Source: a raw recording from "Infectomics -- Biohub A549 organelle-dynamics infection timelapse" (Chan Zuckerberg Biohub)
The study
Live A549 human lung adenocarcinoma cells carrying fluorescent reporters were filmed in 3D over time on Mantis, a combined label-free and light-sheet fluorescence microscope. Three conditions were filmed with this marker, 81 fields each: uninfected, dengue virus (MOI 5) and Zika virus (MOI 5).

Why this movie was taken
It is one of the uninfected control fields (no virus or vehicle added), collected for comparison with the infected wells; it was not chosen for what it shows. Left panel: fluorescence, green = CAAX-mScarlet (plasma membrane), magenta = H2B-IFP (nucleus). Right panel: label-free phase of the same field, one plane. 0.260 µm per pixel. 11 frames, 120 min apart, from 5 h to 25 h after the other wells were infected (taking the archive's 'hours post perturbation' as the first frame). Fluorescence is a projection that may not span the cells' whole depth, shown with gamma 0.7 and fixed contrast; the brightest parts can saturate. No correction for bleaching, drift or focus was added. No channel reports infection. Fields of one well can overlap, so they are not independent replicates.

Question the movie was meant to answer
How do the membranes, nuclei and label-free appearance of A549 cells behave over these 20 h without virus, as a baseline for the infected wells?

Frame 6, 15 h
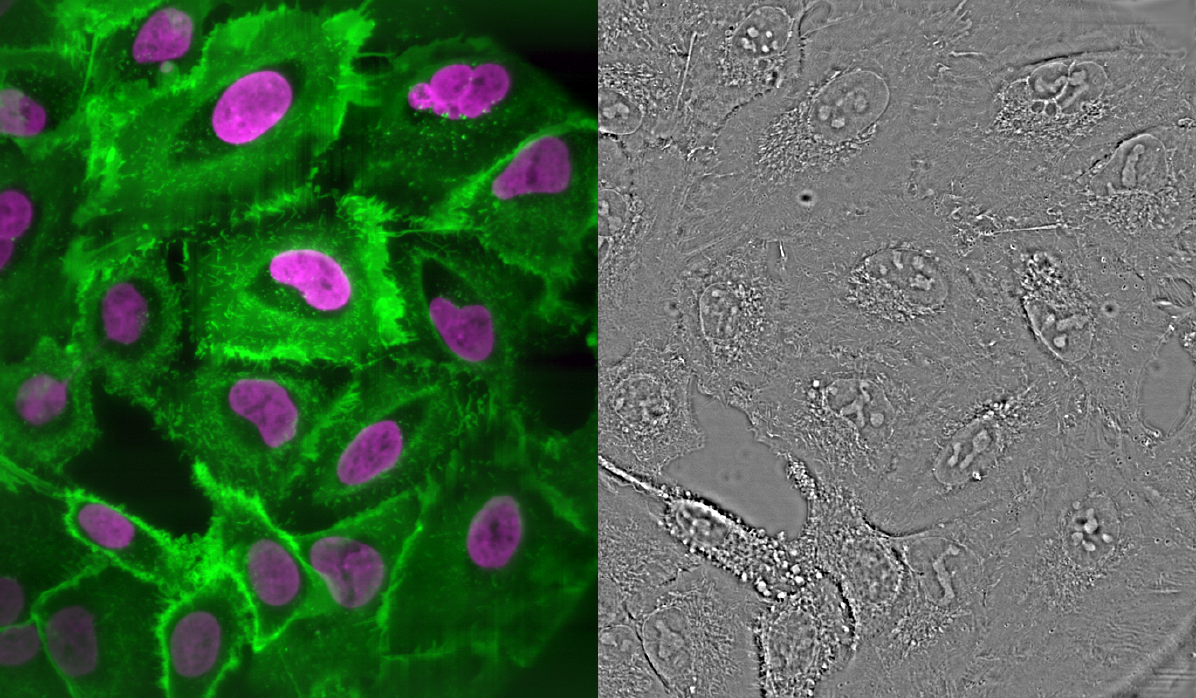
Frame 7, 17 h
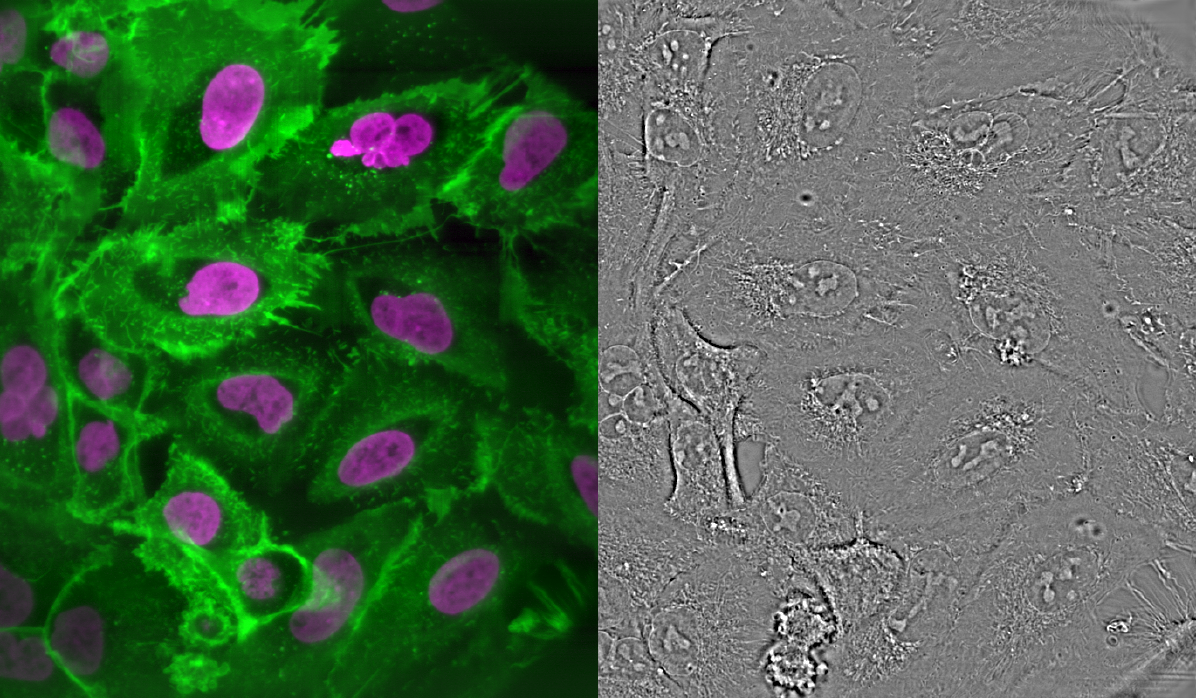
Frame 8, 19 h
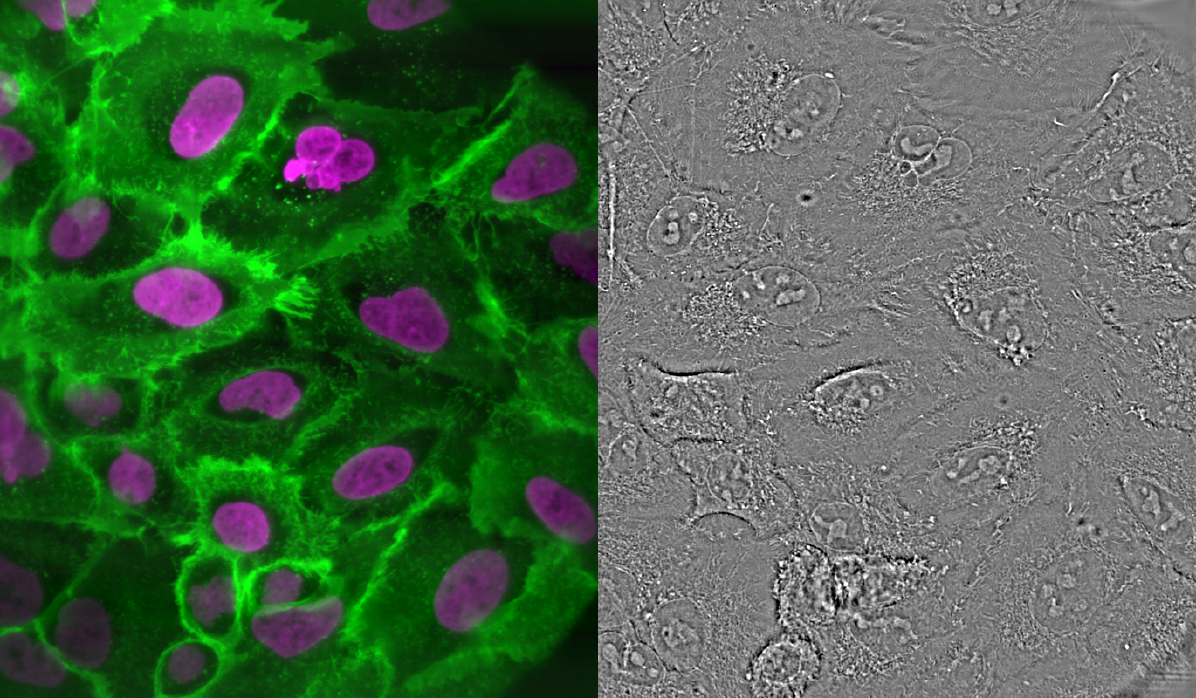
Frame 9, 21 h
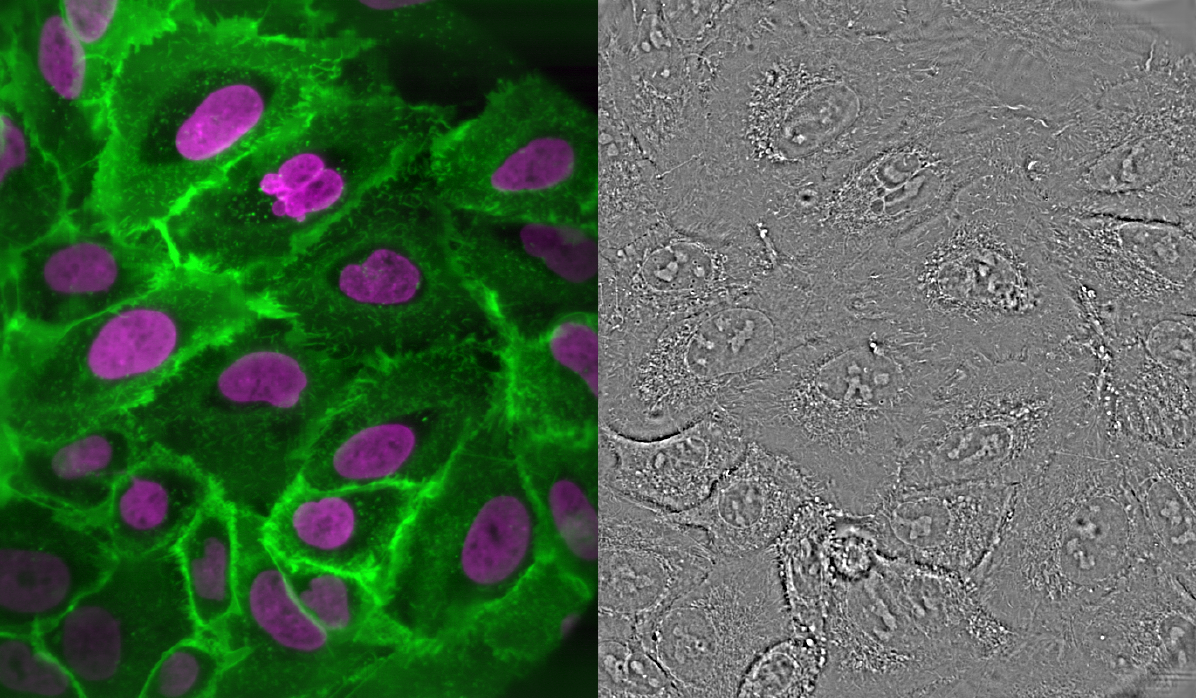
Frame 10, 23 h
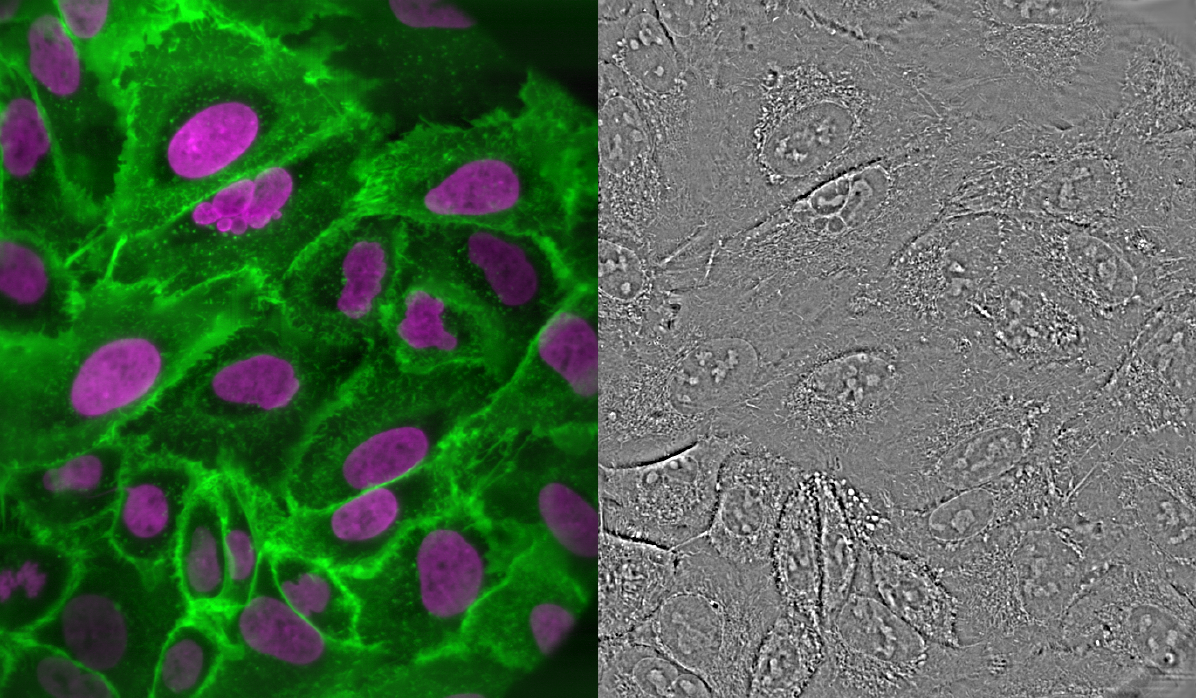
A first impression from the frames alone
Grape-like nucleus repeatedly fans and repacks its lobes for 10 h without collapse. Frames: separate lobes and a small-lobed end are visible from 15 h, pack together at 19–21 h, fan into a row at 23 h and draw together at 25 h, while the cell stays spread and in contact. Known: apoptotic fragmentation normally goes with shrinkage and condensation within hours. Inference: lobes tethered by thin envelope bridges are being moved by cytoskeletal force, so lobe arrangement reports cell shape while lobe number reports an earlier mitotic error or weak lamina.

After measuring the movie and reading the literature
A grape-like nucleus folds up and reopens
In one untreated lung cancer cell, a nucleus divided into several lobes folded into a compact clump and opened back into a row over about 8 hours, while the cell stayed spread.

Cancer cells often carry nuclei divided into lobes. Does one such nucleus in an uninfected A549 cell really rearrange over 10 h, and does it show what the first reader inferred? The second part cannot be tested here: there is no 3D stack, lamin stain, cytoskeletal inhibition or view of the preceding mitosis.

In projection the change is clear for this one nucleus. Two large lobes, an end lobe and several small ones are recognisable from 15 to 25 h. The aspect ratio falls from 1.90 to 1.25 at 21 h and returns to 1.97 at 23 h. The angle through the end lobe and the large lobes closes from 165 to 110 degrees and reopens to 175. Outline overlap drops to 0.81 or less in 3 of 5 steps, against 0 of 12 steps in smooth nuclei. "Repeatedly" is wrong: there is one cycle, and the last change is near placement error.

Could projection alone produce it? A rigid cluster with half-depth up to 4 µm cannot: none of 20 simulations with placement error reached the misfit. At half-depth 8 µm, 3 of 20 did, with tilts near 83 degrees. An affine squash also explains 15 to 21 h, but not 15 to 19 h. Real rearrangement is therefore likely, about 65%, not proven. Depth was not measured.

By eye, 4 of 5 lobed nuclei followed in three movies changed arrangement, and one stayed compact. The firmest is a dumbbell in a control field, whose neck thins from 9.1 to 3.4 µm and recovers to 8.1 µm. These were chosen by eye. Lobed nuclei appear in control and dengue fields and nothing links them to virus.

The cell stays spread and nucleolus-like bodies persist, so apoptosis is unlikely. Walls between the large lobes leave open that some are separate touching nuclei. Tethers, force, mitotic origin and lamina weakness are untested. That arrangement reports cell shape is not supported: the nucleus is most compact when the cell looks elongated.

The end lobe saturates at 17-19 h, at least 1.9 times its neighbour, and falls to 0.85 by 25 h. Reversible compaction is possible; overlap, tilt and saturation are not excluded.

The record has no paper. The nearest opened work tracks surviving multi-compartment nuclei and pleomorphic giant-cell nuclei. HL-60 work supports a microtubule role in lobulation, but short drug treatments had no obvious effect on shape. What is left as new is one measured folding cycle, a modest case of a known kind.

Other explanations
1. Rigid cluster tilting in depth (20%): rejected at half-depth 2.5 and 4 µm, not at 8 µm. 
2. Fully separate touching nuclei rather than tethered lobes (about 35%; compatible with real rearrangement, so not exclusive of the best explanation). Phase and CAAX show walls between large lobes; a dengue cluster opens into visibly separate bodies; a lobe of the second grape nucleus is isolated in projection at 11 h. The dumbbell shows that joined lobes can also move. 
3. Apoptotic fragmentation (<3%): no shrinkage over 10 h, nucleolus-like bodies persist. 
4. Drift, focus, bleaching, display (<5%): estimated shifts after f7 are at most 5 px, and they cannot change internal angles and restore them. The f6-f7 shift estimate (26 px) and the 30% whole-nucleus dimming at f11 do not alter angles but make f11 weaker. Saturation affects C and its surroundings only. 
5. Lobe misidentification: placement was manual; small lobes overlap in f8-9. A and B are unmistakable, C is bright at f7-9, so the angle is the safer measure.

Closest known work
Nearest opened: PMC8035210 (passages read): live tracking of cells with multi-compartment nuclei after mitotic errors; long survival is the same; it is drug-induced and about DNA damage and proliferation, and the passages read do not measure lobe arrangement. PMC9957731 (passages read): long-term membrane and H2B imaging of giant cancer cells with fragmented, pleomorphic nuclei; the same markers and nuclear type, but about division and fusion. PMC516025 (passages read): nocodazole blocks and taxol induces nuclear lobulation in HL-60 cells; it supports a cytoskeletal role, but 2-4 h drug treatment had no obvious effect on shape, which counts against rapid cytoskeletal reshaping. PMC8080619 (passages read; abstract): micronucleus rupture is frequent and irreversible, relevant to lobe C. PMC12863304 (abstract only): paclitaxel alters interphase nuclei through SUN2 and lamin A/C. PMC13378562 (abstract only): lamina wrinkling in giant cells is independent of cell shape and cytoskeletal forces. Left as new: only a measured fold-and-reopen cycle in one untreated multilobed nucleus.

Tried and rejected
Watershed of lobes placed F wrongly in f6-8 and f10-11 and merged lobes in f9; its angles and affine fits were replaced by hand-placed centres. The inscribed-distance neck measure found the dumbbell neck in 11 of 11 frames and none in the grape nucleus. The first 3D rigid fit was unbounded and gave impossible depths. In a check the noise floor was wrong (the same noise was reused in every frame) and is not used; a check returned nothing; a check replaces both. Simulations in a check started from the fitted solution. Cell aspect ratio was not measured: cell cut at f6, border unclear at f10-11. Movie 002007 could not be opened. Searches for lobe rearrangement found no direct match.

